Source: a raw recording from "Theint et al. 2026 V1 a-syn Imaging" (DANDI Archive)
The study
Lewy body dementias involve alpha-synuclein aggregates in cortical neurons and impaired visual perception. Thy1-jRGECO1a mice were injected in primary visual cortex (V1) with alpha-synuclein pre-formed fibrils, which seed aggregates, or a control solution, and imaged awake through a cranial window over the following months.

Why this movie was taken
It is one of many recordings collected to compare spontaneous and visually evoked activity; it was not picked for what it shows and may be uneventful. The awake, head-fixed mouse faces a black screen, with no visual stimulus, 8 months after injection; the file does not say which injection it got. Imaging is in upper layers of V1, 200 µm deep. jRGECO1a brightens in neurons and their processes when they fire; it does not report aggregates. Left: fluorescence, fixed contrast. Right: same field, rise above each pixel's 30th percentile in this clip, black 0% to white +60%; faint flickering grain is photon noise. 150 frames over 59.6 s, each averaging 4 raw frames (10 Hz), so 0.4 s apart; 1.1 µm per pixel. Frames were rigidly aligned and smoothed; motion in depth remains, bleaching is uncorrected. Excerpt of raw frames 598-1197 of 3000.

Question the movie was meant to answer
What spontaneous activity, if any, occurs in this field of V1 without visual stimulation, where and when?

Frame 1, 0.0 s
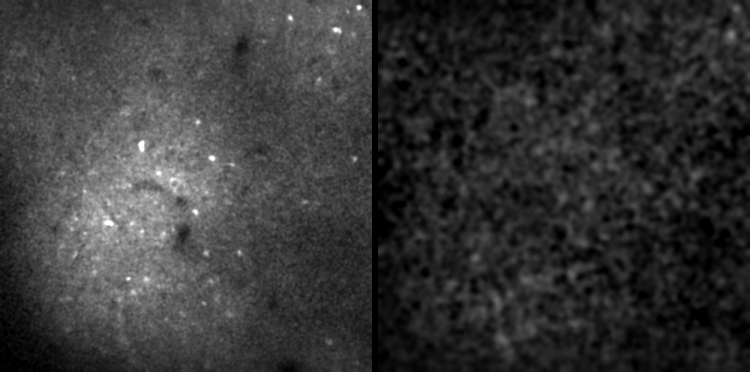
This is layer 2/3 of V1 in an awake mouse, about 200 µm down, where pyramidal neurons sit in a dense felt of dendrites and axons, the neuropil. When a neuron fires, calcium enters through voltage-gated channels and binds jRGECO1a, which brightens within tens of milliseconds. In V1 neurons of other Thy1-jRGECO1a mice, imaged under anaesthesia, the signal then halves in only 110–180 ms [PMC6181368], so brief spiking should appear as a flash in one frame, with little left in the next. Without a visual stimulus, firing must come from recurrent cortical input, thalamic drive and arousal or movement signals. In other work such activity ranges from isolated cells to shared modulation of the neuropil. Alpha-synuclein aggregates could alter this balance, but the injection here is unknown and aggregates are not visible.

No neuron is firing clearly at this moment: the rise map holds only grain over a modest, even neuropil elevation, with no cell-shaped flash above it. The resting indicator shows mostly diffuse neuropil, strongest in one broad patch, with few distinct somata. Blood vessels, which lack the indicator, probably make the dark curved segment and dark spots. The compact bright puncta show no matching rise; they are probably indicator trapped in lysosomes, where jRGECO1a accumulates and stops responding in other mice [PMC4846379, PMC6181368], or autofluorescent lipofuscin.

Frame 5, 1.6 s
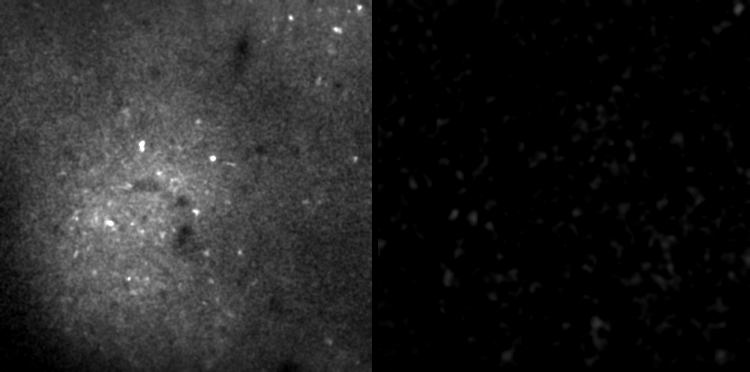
A sparse group of layer 2/3 neurons fires nearly together, breaking the opening quiet. By 0.4 s four soma-sized spots, spread over about 170 µm, have risen within one frame, while the neuropil between them shows no matching surge. This looks like a small co-active ensemble, probably sharing recurrent or arousal-related input, rather than a travelling wave; 0.4 s sampling cannot order their onsets.

The cells then diverge. Two are strongest at 0.4 s and fade from there, as expected for calcium clearance after a brief burst. The brightest, a ring-shaped soma, peaks at 0.8 s and falls by half at 1.2 s, whereas its neighbour, about 55 µm away, peaks with it but fades more slowly. Because jRGECO1a clears quickly, rises lasting two or three frames probably mean spiking that continued rather than a single early burst.

By 1.6 s the whole field has dimmed by several per cent. Light absorption or loss of focus would dim or blur the bright puncta too, yet they hold their contrast, so the neuropil has probably lost shared input. The slowest cell still stands a little above its dim surroundings, so it has not fully gone silent.

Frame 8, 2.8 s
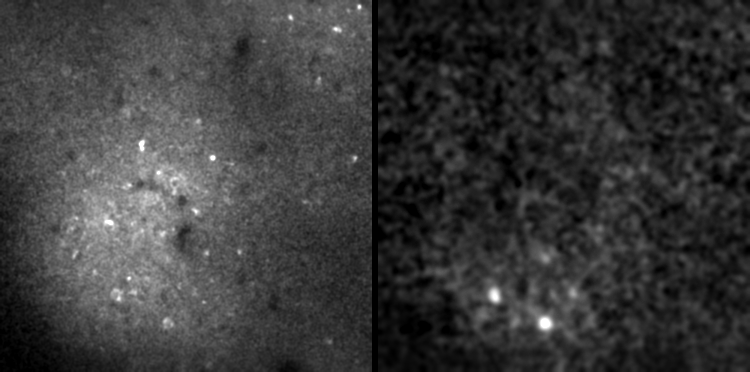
Two layer 2/3 neurons about 60 µm apart now fire strongly, in sequence or nearly so. The first is the same ring-shaped soma that fired hardest in the ensemble at 0.4–0.8 s. It rises again by 2.4 s, while the rest of the map is almost black, and brightens further by 2.8 s, when the second cell, silent in that ensemble, appears at high contrast. None of the other ensemble members joins clearly, so this neuron can fire with different partners. The stepwise rise suggests that it spiked earlier and kept spiking, while the second was recruited within the last 0.4 s. Two fainter spots nearby may be weakly active cells. Shared local input could link the pair, but one coincidence does not show a connection.

Fluorescence across the field sits about 10% below its usual level at 2.0–2.4 s and rebounds in one frame at 2.8 s. The bright puncta stay as sharp in the dim frames as before, so the tissue has not left focus. A lull in shared synaptic and axonal activity followed by a neuropil surge fits better, and the two cells fire as that surge begins. Arousal could drive both, but nothing here records it.

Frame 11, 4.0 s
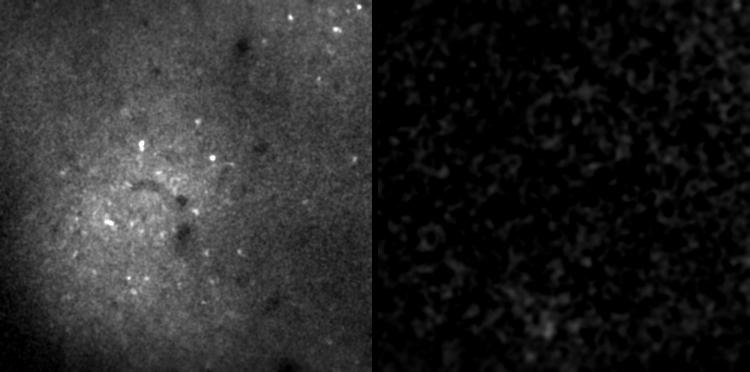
The two active neurons fall silent. The ring-shaped soma of the early ensemble loses about two thirds of its rise by 3.2 s. The other fades in steps, still bright at 3.2 s, weak at 3.6 s and barely traceable at 4.0 s. Both declines fit the end of spiking followed by calcium extrusion, uptake into stores and unbinding from jRGECO1a: the indicator in these mice is fast enough for the first cell's drop, and the slower second cell probably kept spiking past 2.8 s. A third, weaker site beside the dark vessel in the upper field rises as they fade, peaks at 3.2 s and declines over the next two frames, so it too may be a neuron that fired briefly.

The neuropil is brightest at 3.2 s, about 10% above its usual level, eases at 3.6 s and drops slightly below that level by 4.0 s. A rise and fall spanning the whole field over about a second fits a burst of shared synaptic and axonal activity that then subsides. The puncta stay in focus through it, so depth movement explains it poorly.

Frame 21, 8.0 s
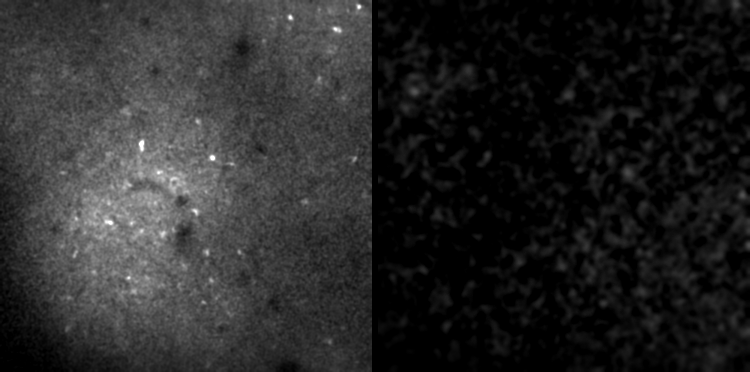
The network stays mostly quiet for these four seconds, and one layer 2/3 neuron provides the clearest firing. A soma-sized patch, about 13 µm across, just above and to the left of the vessel segment is barely raised at 6.8 s, stands out against a nearly black rise map at 7.2 s, has lost half its rise by 7.6 s and is close to baseline by 8.0 s, as expected for a brief spike or short burst followed by calcium clearance. No other cell flashes with it, so this looks like isolated firing rather than another ensemble event. The same site was slightly raised at 6.0 s, perhaps from a few earlier spikes, but that is close to the background. A fainter spot at the lower margin at 4.8 s is too weak to call.

The neuropil brightens weakly across the whole field at 6.0 s and is dark again by 6.8 s, a swing of about 10%. Shared synaptic input probably rises and falls here, since the bright puncta keep their contrast. A small ring-shaped soma beside the vessel shows no clear rise and is probably resting.

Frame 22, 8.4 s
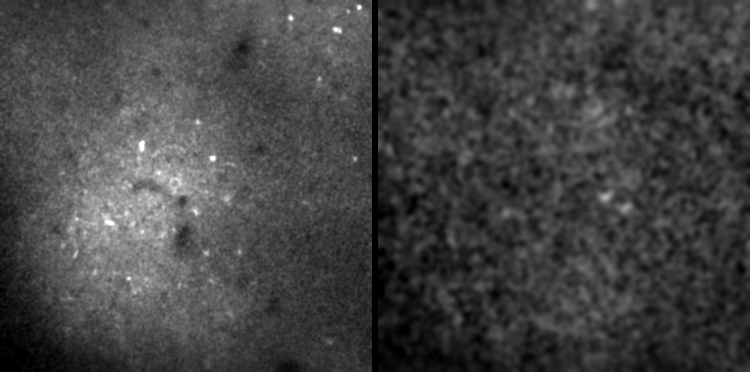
The neuropil brightens by more than 10% across the whole field within one frame, so the quiet stretch ends in a burst of activity shared by the network. All four quarters of the field rise together, in proportion to their resting indicator, while the bright puncta gain nothing. That is what calcium entering axons and dendrites would do, and what extra light or a change of focus would not. In other V1 recordings neuropil signals are likewise coherent over at least 200 µm [PMC5519560]. The cause, perhaps arousal or shared thalamic input, is not recorded.

Two small sites to the right of the vessel rise above this level, about 25 µm apart and close to soma-sized. Neither stood out at 8.0 s, and the nearer one now also appears as a faint spot in the resting fluorescence. They are probably two neighbouring layer 2/3 neurons beginning to spike on the shared input, although parts of dendrites moving into focus could look similar. Their contrast is modest, well below that of the pair at 2.8 s.

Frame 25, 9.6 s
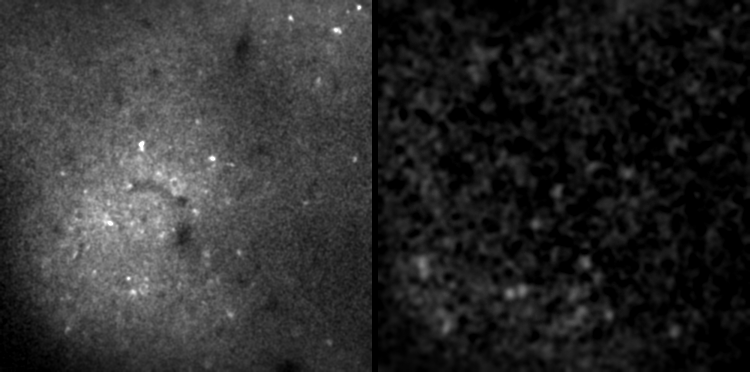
The shared neuropil burst fades over about a second without turning into strong cellular firing. It is still about 10% up at 8.8 s and 7% up at 9.2 s, and nearly back to its usual level by 9.6 s, with the lower left the last to dim. The fall is too even across the field to call a travelling wave.

The two sites to the right of the vessel lose their rise within one frame, by 8.8 s. The indicator clears fast enough for brief spiking to end this way, so the quick loss does not count against firing. The patch above the vessel and the spot near the right edge at 8.8 s are also gone by 9.2 s.

In these frames the pattern of puncta and the vessel outline do change more than at most times, so the tissue probably shifted slightly in depth. That weakens the small new sites more than the neuropil signal: the paired spots below the vessel at 9.6 s match newly sharp puncta and are probably refocused structures. One weak spot below and to the right of the vessel persists from 8.8 to 9.6 s; it could be a modestly active neuron.

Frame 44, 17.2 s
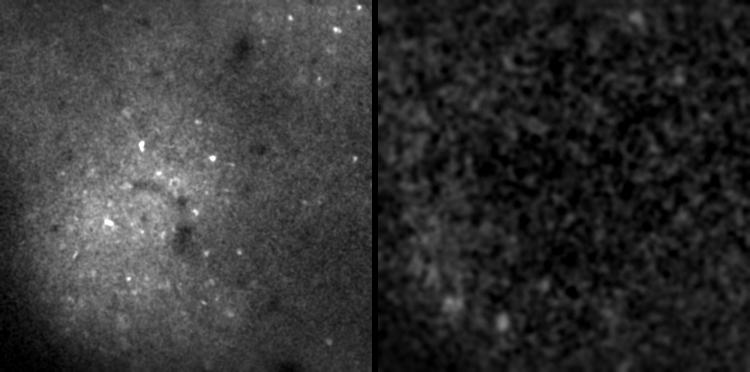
The network stays sparsely active, with brief signals at a few sites and no strong ensemble like the one near 0.4 s. The neuron above and to the left of the vessel that fired at 7.2 s brightens again at 10.0 s, then fades. A second site left of the vessel rises at 10.4 s, peaks at 10.8 s, is still bright at 11.2 s and is gone by 12.0 s. That gradual course over several frames fits a short spike train better than a structure flicking through focus, though it overlaps a bright punctum. Beside the strongest cell of the early ensemble, a compact site jumps at 14.0 s and decays over the next two frames.

A site toward the lower left is raised from 10.4 s, strongest at 11.6–12.0 s, and lingers weakly to 14.4 s before returning at 16.0 s; this may be a neuron spiking intermittently at a low rate. An elongated structure at the lower margin brightens at 11.2–11.6 s, possibly a dendrite. At 17.2 s two spots appear in the lower field, roughly 55 µm apart; the stronger matches a faint, soma-sized ring, so this neuron has probably just fired.

The neuropil brightens at 10.4–10.8 s, is darkest at 16.4 s and is rising again by 17.2 s, most in the lower left. These small swings probably follow shared input, since puncta keep their contrast.

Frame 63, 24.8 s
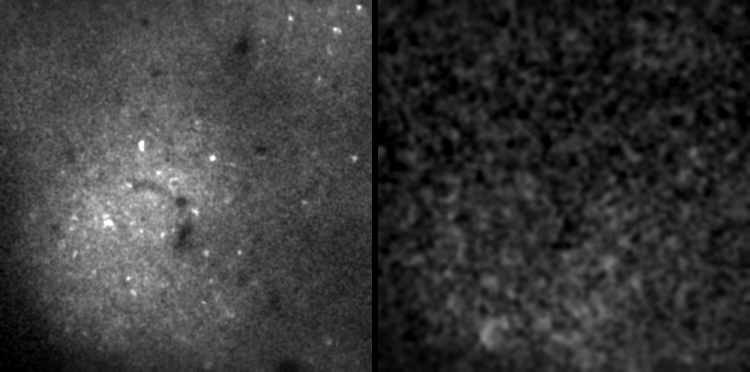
The neuropil surges across the whole field at 17.6 s, about 10% above its usual level, and a few neurons fire with it. The lower-field neuron flagged at 17.2 s stays raised, and a ring-shaped soma near the upper margin, beginning to rise at 17.2 s, becomes clear. The surge spends itself by 18.4 s, fading last in the upper left. Its even spread, with puncta unchanged, fits shared synaptic and axonal activity rather than movement.

Both neurons then fire again without a surge behind them. At 19.2 s the upper soma brightens for one frame, and the lower-field neuron rises and stays up to 20.0 s, joined at first by a site about 65 µm to its left. The upper soma flashes a third time at 22.0 s. Repeated rises at fixed places, several of them soma-shaped, make intermittent spiking likely. At 20.8 s a small signal appears about 20 µm from the lower-field neuron, possibly a neighbour. By 24.8 s a broader, low-contrast disc lies just below these sites; at roughly 25–30 µm it may be an active neuron slightly out of plane, or a patch of neuropil.

The neuropil brightens more weakly at 20.4–20.8 s, is darkest at 24.0 s, then rises by about 7% at 24.8 s, most in the lower field, so shared activity is not always uniform.

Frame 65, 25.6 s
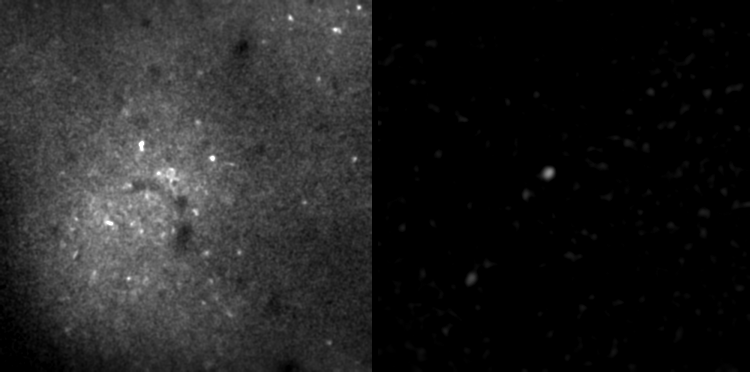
A neuron just above the vessel segment fires as the shared neuropil activity dies away. At 25.6 s a soma-sized patch, absent at 25.2 s, rises by about 40% directly against the small ring-shaped soma noted earlier, their centres some 12 µm apart. The ring-shaped soma itself stays where it was, still clear and not raised, so the newcomer is probably a neighbouring cell rather than the same soma displaced. A slight focus change cannot be excluded in this single frame.

Two weaker sites rise with it, one about 35 µm away inside the vessel's curve and one roughly 145 µm away toward the lower left. Their simultaneous appearance could reflect shared input, but both are small.

The broad disc in the lower field is gone by 25.2 s, replaced by a smaller spot about 25 µm away. That spot sits on the lower-field neuron that was active at 17.2–20.0 s, so this cell has probably fired again briefly.

The neuropil falls from about 7% above to 7% below its usual level within 0.8 s, alike in all quarters. Bright puncta keep their contrast, so this is probably a real lull in shared activity rather than defocus.

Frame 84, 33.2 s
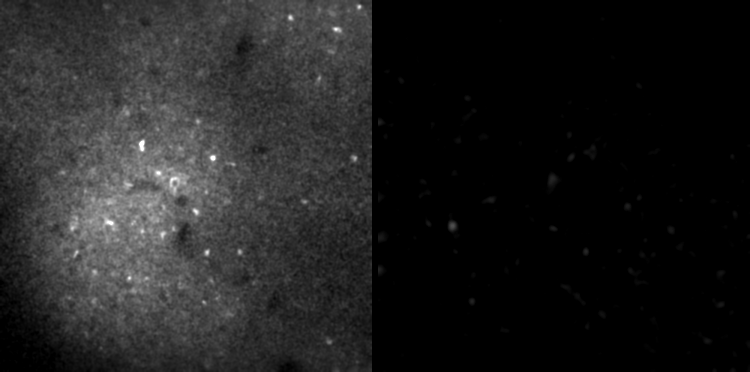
The network fires sparsely over these 7.6 s, mostly in single neurons. The neighbour of the ring-shaped soma fades over two frames, still raised at 26.0 s and nearly gone by 26.4 s, as calcium clearance would predict. At 26.4 s the ring-shaped lower-field soma that led the early ensemble fires again, alone: it jumps by more than a third and is almost back to baseline by 26.8 s. It rises once more, weakly, at 29.2 s.

Smaller signals follow. At 29.6 s a compact spot in the lower field coincides with a bright punctum, so refocusing is likely. At 30.8 s another, above the vessel, matches a soft, soma-sized patch and decays over two frames, which is closer to firing. At 32.4 s the neighbour of the ring-shaped soma flashes again at the same place, decays at 32.8 s and is gone by 33.2 s, when a site left of the vessel appears against a dark map. The repeat makes the 25.6 s event more credible as firing.

The neuropil drops about 13% at 28.0 s, recovers by 28.8 s, brightens mainly in the right half at 31.2 s and falls again by 33.2 s. The ring-shaped soma and puncta stay sharp through both troughs, so these are probably lulls in shared synaptic and axonal activity, not movement.

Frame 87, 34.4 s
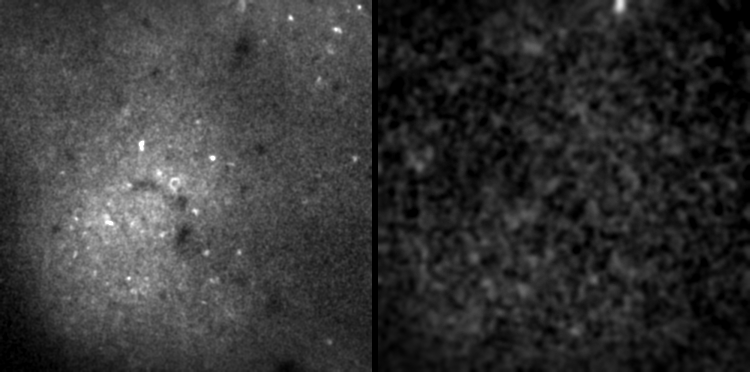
A neuron at the upper margin of the field probably fires here, giving one of the strongest local signals of the minute so far. It shows no rise at 34.0 s, then is up by about 40% at 34.4 s, and a matching bright, slightly elongated structure appears in the fluorescence. It is about 10 µm wide and cut off by the border, so it could be part of a soma or a thick proximal dendrite. A single frame cannot exclude tissue shifting in at the edge, but its contrast far exceeds the surrounding change.

The spot left of the vessel at 33.2 s is gone by 33.6 s, consistent with a brief transient and fast indicator clearance. The neuropil is at its quietest at 33.6 s, about 11% below its usual level, then brightens in steps across the field at 34.0 and 34.4 s to about 5% above it. Puncta and the ring-shaped soma keep their sharpness through this swing, so returning shared synaptic input is the likelier cause, and the margin neuron fires at its height.

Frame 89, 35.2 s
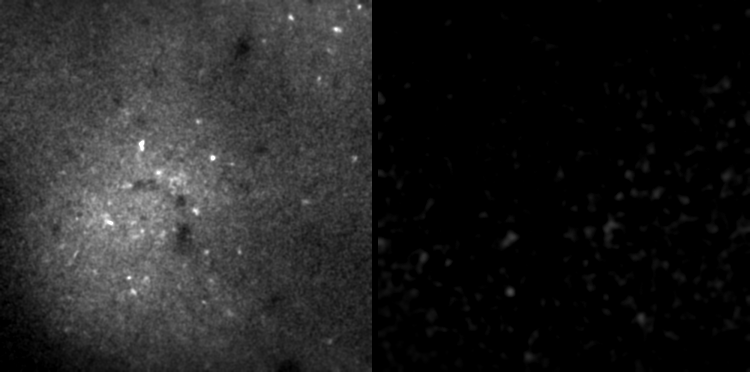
The brief burst of shared activity ends here, and the neuron at the upper margin falls silent with it. Its rise drops to about 15% by 34.8 s and is close to baseline at 35.2 s. A loss of roughly two thirds in 0.4 s fits the fast jRGECO1a decay of these mice, and the lingering residue favours firing over a structure that merely shifted in at the edge.

At 34.8 s several compact sites rise together. A pair in the upper field, about 33 µm apart and one overlapping a faint soma-sized patch, could be neurons firing briefly. The lower-field sites lie among bright puncta and may be refocused structures; one, at a punctum that also flared at 29.6 s, stays weakly raised at 35.2 s.

By 35.2 s the neuropil has fallen to about 6% below its usual level throughout the field, with faint remnants of the rise mainly in the lower and right parts. The vessel outline and the ring-shaped soma change a little, but puncta contrast barely falls, so most of this drop is probably a real lull in shared synaptic activity.

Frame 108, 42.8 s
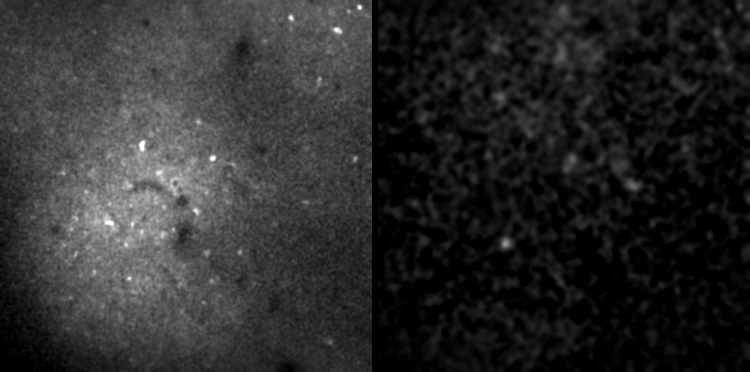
The network stays sparsely active, with two possible small group events. At 36.0 s a faint ring-shaped soma in the lower field brightens for one frame, together with a compact site about 30 µm away that had been rising since 35.2 s. At 39.2 s three sites left of the vessel rise together along about 120 µm. The upper keeps half its rise at 39.6 s, while the others have almost lost theirs; all three are back to baseline by 40.4 s. This fits brief calcium transients, perhaps on shared input, although structures leaving focus could also contribute because the upper site includes a punctum.

Single sites follow: one in the lower field at 40.8 s, which decays over two frames, one in the right half at 41.6 s, and one below and left of the vessel at 42.8 s. The last matches a newly visible punctum, so refocusing is as likely as firing. A weaker rise at 41.6 s, about 20 µm from the lowest of the 39.2 s trio, could be that cell again or a neighbour.

The neuropil dips to about 7% below its usual level at 36.4 s, recovers by 37.6 s and then varies little. Puncta are at least as sharp in the dip as before, so it probably reflects less shared input.

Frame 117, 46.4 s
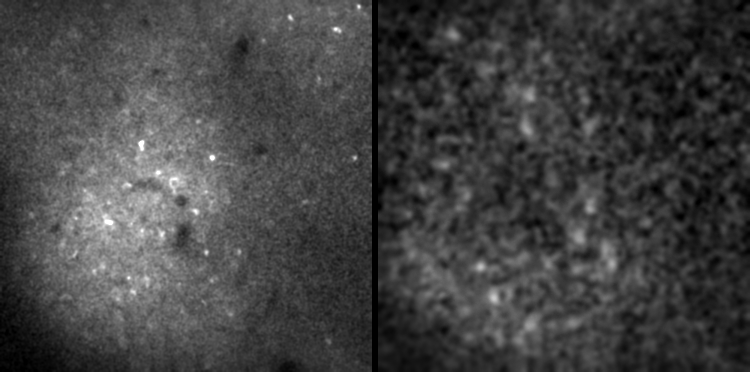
The ring-shaped lower-field neuron that led the ensemble at 0.4 s fires again. It begins to rise at 43.6 s, peaks at 44.0 s with a matching bright patch in its soma, has lost two thirds of that by 44.4 s, and rises once more at 46.4 s. Two weaker sites, about 30 and 55 µm away, rise with it at 44.0 s and may share its input. An elongated rise further left lasts from 43.2 to 44.0 s, possibly an active process. The 42.8 s spot leaves a clear residue at 43.2 s, so a decaying calcium transient is somewhat likelier than I suggested. A soma-sized site in the upper left flashes at 46.0 s.

The neuropil falls to about 9% below its usual level at 45.2 s, then rebuilds to about 11% above it at 46.4 s, strongest in the lower field. The puncta keep their contrast at both extremes, so this is probably a lull followed by a burst of shared synaptic and axonal activity.

Two other members of the early ensemble rise with this burst. The modest spot beside the vessel shadow at 46.4 s sits exactly on one of them, and a site left of the vessel sits on another. Three of the four early cells are therefore becoming active together again.

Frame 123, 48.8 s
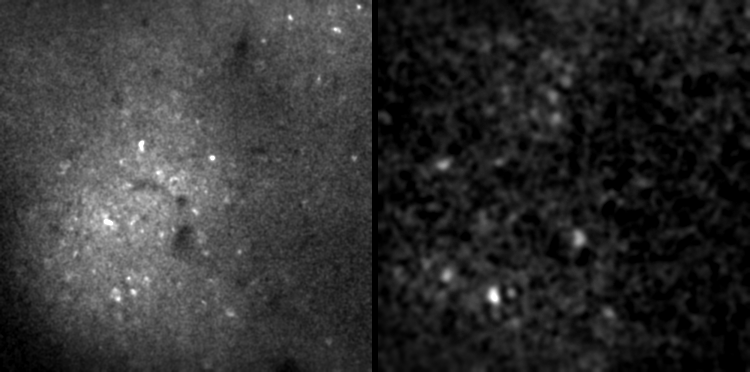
The ensemble of 0.4 s re-forms: the same four neurons are active again, and by 48.4–48.8 s all are raised at once. The ring-shaped lower-field cell leads as before. It jumps by about 70% at 46.8 s, dips but stays high at 47.2–47.6 s, then climbs again by 48.4 s. Repeated spike bursts, with calcium only partly cleared between them, explain this well.

The second member, about 155 µm away and left of the vessel, stays raised throughout and peaks at 48.4 s. The third, beside the vessel shadow, is raised at 46.8 s, weakens, and is strongest at 48.8 s. The fourth, about 55 µm from the leader, joins only at 48.4 s. Their different time courses argue against one focus shift revealing them all, although the plane does change slightly near 48.8 s and may alter their brightness. Ensembles that recur in spontaneous activity are known from layer 2/3 of visual cortex in other awake mice [PMC8376248], and shared recurrent input is a plausible cause. A fifth neuron near the lower margin, about 65 µm from the leader, fires briefly at 47.6 s.

The neuropil stays 5–11% above its usual level until 48.4 s and eases at 48.8 s, the most sustained shared activity so far, so the reactivation happens on raised background input.

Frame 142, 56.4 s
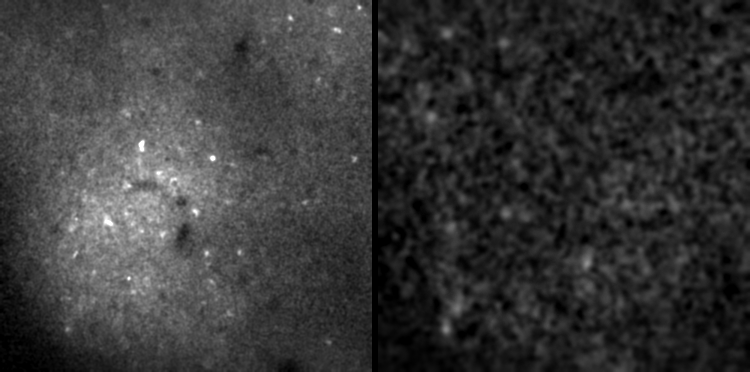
The re-formed ensemble disperses. Its other three members lose most of their rise by 49.2–49.6 s, while the ring-shaped leader fires on: it dips at 49.6 s, rebounds at 50.0 s, then declines and is silent by 51.2 s. Such a staggered end fits spiking that stops at different times in each cell, with fast calcium clearance. A slight focus change at 48.8–49.6 s may have exaggerated part of the fade.

Other neurons take turns. A soma in the upper left, which flashed weakly at 46.0 s, fires strongly at 50.8 s and again at 56.0 s, with residue after each. Another near the left edge flashes at 52.0 s, and one at the right edge at 53.6 s. The neighbour of the ring-shaped soma rises modestly at 54.4 s. About 60 µm from the leader, toward the lower left, the lowest site of the 39.2 s trio is raised at 51.2 and 52.8 s and weakly at 53.6 s; it overlaps a punctum, so intermittent spiking is likely but not certain.

The neuropil is raised at 50.8 and 52.0 s, then falls to its lowest level, about 14% below usual, at 54.0 s and recovers by 54.8 s. Vessel, ring-shaped soma and puncta hold steady, and puncta do not dim as they would behind extra blood, so this is probably a brief silence in shared synaptic activity.

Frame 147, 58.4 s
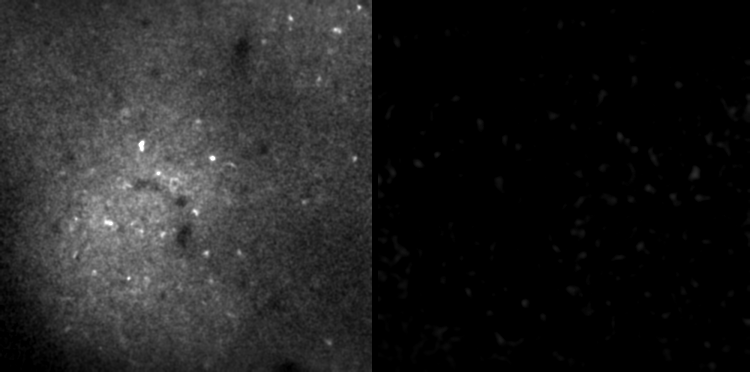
The network winds down over these two seconds, after a few scattered sites light up. At 57.2 s two soma-sized sites left of and above the vessel, about 85 µm apart, rise modestly together. Both have been active before: the lower is the neuron that fired at 7.2 and 10.0 s, and the upper matches the soft patch that brightened at 30.8 s. Recurrence at fixed places favours brief spiking over chance focus shifts. The lower-left site seen at 51.2–53.6 s is weakly raised at 56.4–56.8 s, stronger at 57.2 s and lost by 57.6 s, which fits intermittent spiking. At 57.6 s a compact site in the lower field flashes where one did at 40.8 s.

The neuropil declines from about 6% above its usual level at 56.4 s to near that level at 57.2–57.6 s, then to about 7% below it by 58.4 s. The ring-shaped soma and puncta stay clear and equally bright through this fade, so neither defocus nor light absorption by blood explains it well. A lull in shared synaptic and axonal input is the likeliest reading.

